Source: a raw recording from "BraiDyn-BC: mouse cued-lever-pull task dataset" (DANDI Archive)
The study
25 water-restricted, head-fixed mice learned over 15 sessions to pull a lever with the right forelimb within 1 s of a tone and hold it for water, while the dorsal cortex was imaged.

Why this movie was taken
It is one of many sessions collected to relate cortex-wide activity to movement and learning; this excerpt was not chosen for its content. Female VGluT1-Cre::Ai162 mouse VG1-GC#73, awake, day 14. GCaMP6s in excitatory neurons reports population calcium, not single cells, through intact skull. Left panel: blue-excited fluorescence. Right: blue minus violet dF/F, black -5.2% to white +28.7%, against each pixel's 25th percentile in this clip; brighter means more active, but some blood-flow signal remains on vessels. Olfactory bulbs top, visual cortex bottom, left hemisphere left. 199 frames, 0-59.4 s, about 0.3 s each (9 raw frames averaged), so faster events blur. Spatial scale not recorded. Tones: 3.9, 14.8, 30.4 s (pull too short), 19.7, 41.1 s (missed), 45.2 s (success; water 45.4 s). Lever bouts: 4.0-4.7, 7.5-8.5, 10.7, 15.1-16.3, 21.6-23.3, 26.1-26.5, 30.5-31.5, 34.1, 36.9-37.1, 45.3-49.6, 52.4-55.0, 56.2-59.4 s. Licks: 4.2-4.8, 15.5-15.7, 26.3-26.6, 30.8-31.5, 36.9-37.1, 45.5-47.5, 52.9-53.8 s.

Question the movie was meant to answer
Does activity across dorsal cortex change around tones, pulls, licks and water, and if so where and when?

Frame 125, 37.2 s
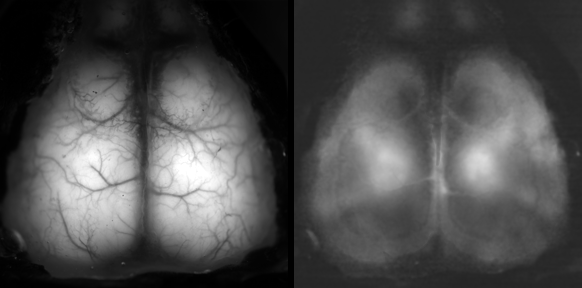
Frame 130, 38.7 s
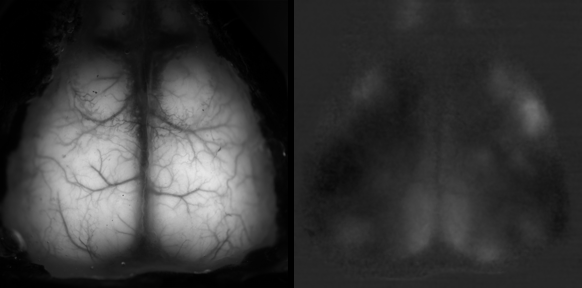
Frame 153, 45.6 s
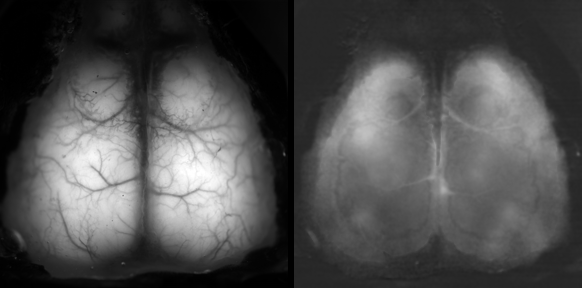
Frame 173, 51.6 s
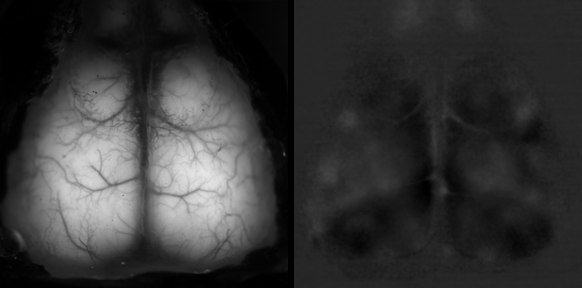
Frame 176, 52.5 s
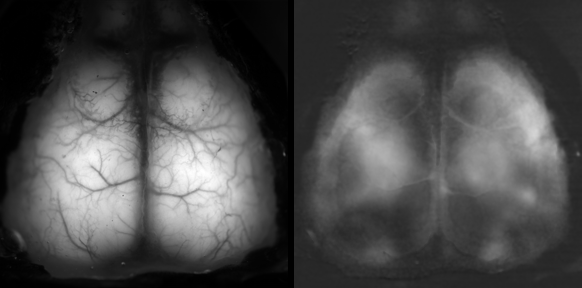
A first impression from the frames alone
Focal bilateral silence of limb cortex far from any preceding movement. Seen: at 42.3 s two rounded troughs sit almost exactly where the limb foci appear in active states, while visual cortex is raised. The notes report both limb territories deeply low at 41.1 s and below rest again at 45.3 s. The last logged pull and lick ended at 37.1 s, so a delayed blood-volume response to a recent movement is a weaker explanation here than after other bouts. Similar limb-centred lows occur near the tones at 15.0 and 30.3 s. Inference: limb cortex may be actively quieted during immobility or waiting, with loss of postural input, inhibition before action, or poor engagement on the missed trial as candidates.

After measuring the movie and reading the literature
Limb cortex dips while mouse is still
Around one missed tone, the blood-corrected signal over the mouse's limb cortex briefly sank below its surroundings, but more than half of that dip came from the subtracted violet reference, and similar dips occurred at other times and in other cortical areas, so active silencing is not shown.

First, what could not be tested or came out against a simple story. Raw violet frames and body video were unavailable, so the cause of the violet rise is inferred. Violet does not explain limb lows in general: it supplies over half the focal depth in 23 of 74 focal frames over six movies. And a true calcium fall, hidden in blue by falling blood absorption, cannot be excluded.

Between movements, the cortex representing the limbs falls to a low level. The flagged frame is real in the corrected panel: at 42.3 s both limb territories are near -5% while visual cortex is raised. It is not one silence across the missed tone. Limb cortex rises at 41.4 and 44.1 s, only 5 of 17 frames are focal lows, and values as low occur in other quiet gaps, with the minimum at 35.4 s. Nor is the pattern special to limb cortex: 18 of 40 other mirrored disc pairs show at least as many focal-low frames.

What is the trough made of? Blue limb signal at 42.3 s is only -0.9%, at its 18th percentile and hardly different from its surroundings, while implied violet is +4% in a limb-shaped patch. Violet supplies 54-82% of the focal depth in all five flagged frames. That largely meets the first reader's own refutation criterion.

Five seconds without a logged pull does not rule out blood flow. A kernel learnt from blue on two other days of this mouse predicts limb violet here (r 0.86; shifted maximum 0.20), although it accounts for only half of the value at 42.3 s, and surrounding cortex predicts nearly as well. Pial-vessel slopes of 1.0-1.3 do not show that the subtraction is too strong. Regression correction abolishes the focality but is not trustworthy in limb cortex, where its slope is near zero.

Nothing links the low to missing the tone. Four misses had, if anything, higher pre-tone limb signal than fifteen hits (p 0.12; relative to surround p 0.57), too few to settle it. The successful 45.2 s tone was preceded by an equal low. Active inhibition is untested.

In the passages read, the source paper describes pull-aligned activation, not this trough. The nearest opened work, PMC11209646, reports movement-coupled neural and blood signals strongest in limb somatosensory areas; PMC12119086 documents uneven, behaviour-linked haemodynamic occlusion. My conclusion, for this one window: an ordinary resting floor of movement-coupled cortex, made focal mainly by the violet subtraction.

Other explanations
1. Real modest passive calcium fall in limb cortex from lack of movement or postural input, masked in blue by blood change: about 0.35 as a contributor here (compatible with the main explanation). For: blue-carried focal lows elsewhere, e.g. -5.0% blue of -5.6% at 21.9 s on day 13 of this mouse; vessel slopes at or above 1. Against: blue at 42.3 s is at the 18th percentile and hardly focal; similar focal lows are common in non-limb discs.

2. Active inhibition before action or while waiting: about 0.07. For: several lows end within 1 s of a pull. Against: many do not; no inhibitory readout or body video. Untested.

3. Poor engagement on the miss: about 0.07. Pre-tone corrected limb was +2.5% on 4 misses, -0.4% on 15 hits, -0.8% on 7 short pulls. Miss minus hit is +2.9% (permutation p 0.12), or +0.9% relative to surround (p 0.57); misses individually +3.3, -3.6, +0.9, -0.6 relative to surround. No support, but 4 misses cannot exclude an effect. Note the 41.1 s miss is the lowest of the four.

4. Display, clipping, drift or splice artefact: under 0.05. Bilateral and smooth; 0.7-1.7% of limb pixel-frames clipped. Camera-offset choice (0-1595) leaves blue limb minus ring at -0.4%.

5. Calcium-dependent violet fluorescence of opposite sign: about 0.15 as a contributor. Against: lag rather than an instantaneous mirror. Not tested directly.

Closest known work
PMC11209646 (opened at keyword passages), the nearest: wide-field voltage and haemodynamics in head-fixed mice. Same: upper and lower limb somatosensory areas carry the strongest movement-period coupling with arousal, which the authors link to limb movement in fidgeting. Differs: voltage indicator, no lever task, correlations rather than troughs. What is left as new is only one instance of a limb-shaped violet rise in stillness making a focal corrected low; not a biological finding.

PMC12119086 (opened at keyword passages): GFP changes from haemodynamic occlusion are uneven over cortex, behaviour-linked and comparable in size to activity-sensor signals. Same caveat; mainly two-photon in V1 and ACC.

PMC8608657 (opened at keyword passages): wide-field protocol removing blood signals by PCA/ICA; same contamination problem, no limb trough.

PMC9010417 (not opened, abstract only): locomotion and sensory-evoked cortical haemodynamics; no calcium trough described there.

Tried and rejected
Sustained silence over frames 136-152: rejected. Miss-specific low: no support, underpowered. "Violet causes limb lows in general": rejected, 23 of 74 focal frames over six movies. "Focal lows are a limb speciality": not supported.

"Limb below surround in stillness" as a rule: mixed. With load <=0.5 and >2.5 s after a pull, corrected limb minus surround is -1.3 (main, 26 frames), -6.2 (3), -4.2 (3), -2.3 (28), -0.1 (14), -0.3 (10); in blue alone +0.7, -5.5, -1.4, -1.1, +0.7, +0.4. With a looser >1 s rule main is +0.2 corrected.

First kernel test (r 0.93) discarded as partly circular; redone from blue. Vessel-slope weighting: 2-9 segments per movie, biased upward by shared noise, not decisive. Regression correction: invalid in limb cortex (slope -0.01).

Processing: 9-frame averaging (0.3 s) can blur but not create a low lasting about 1 s. The 25th-percentile baseline, the 1:1 subtraction and the choice of this minute can set its depth and focality. 8-bit inversion limits precision.

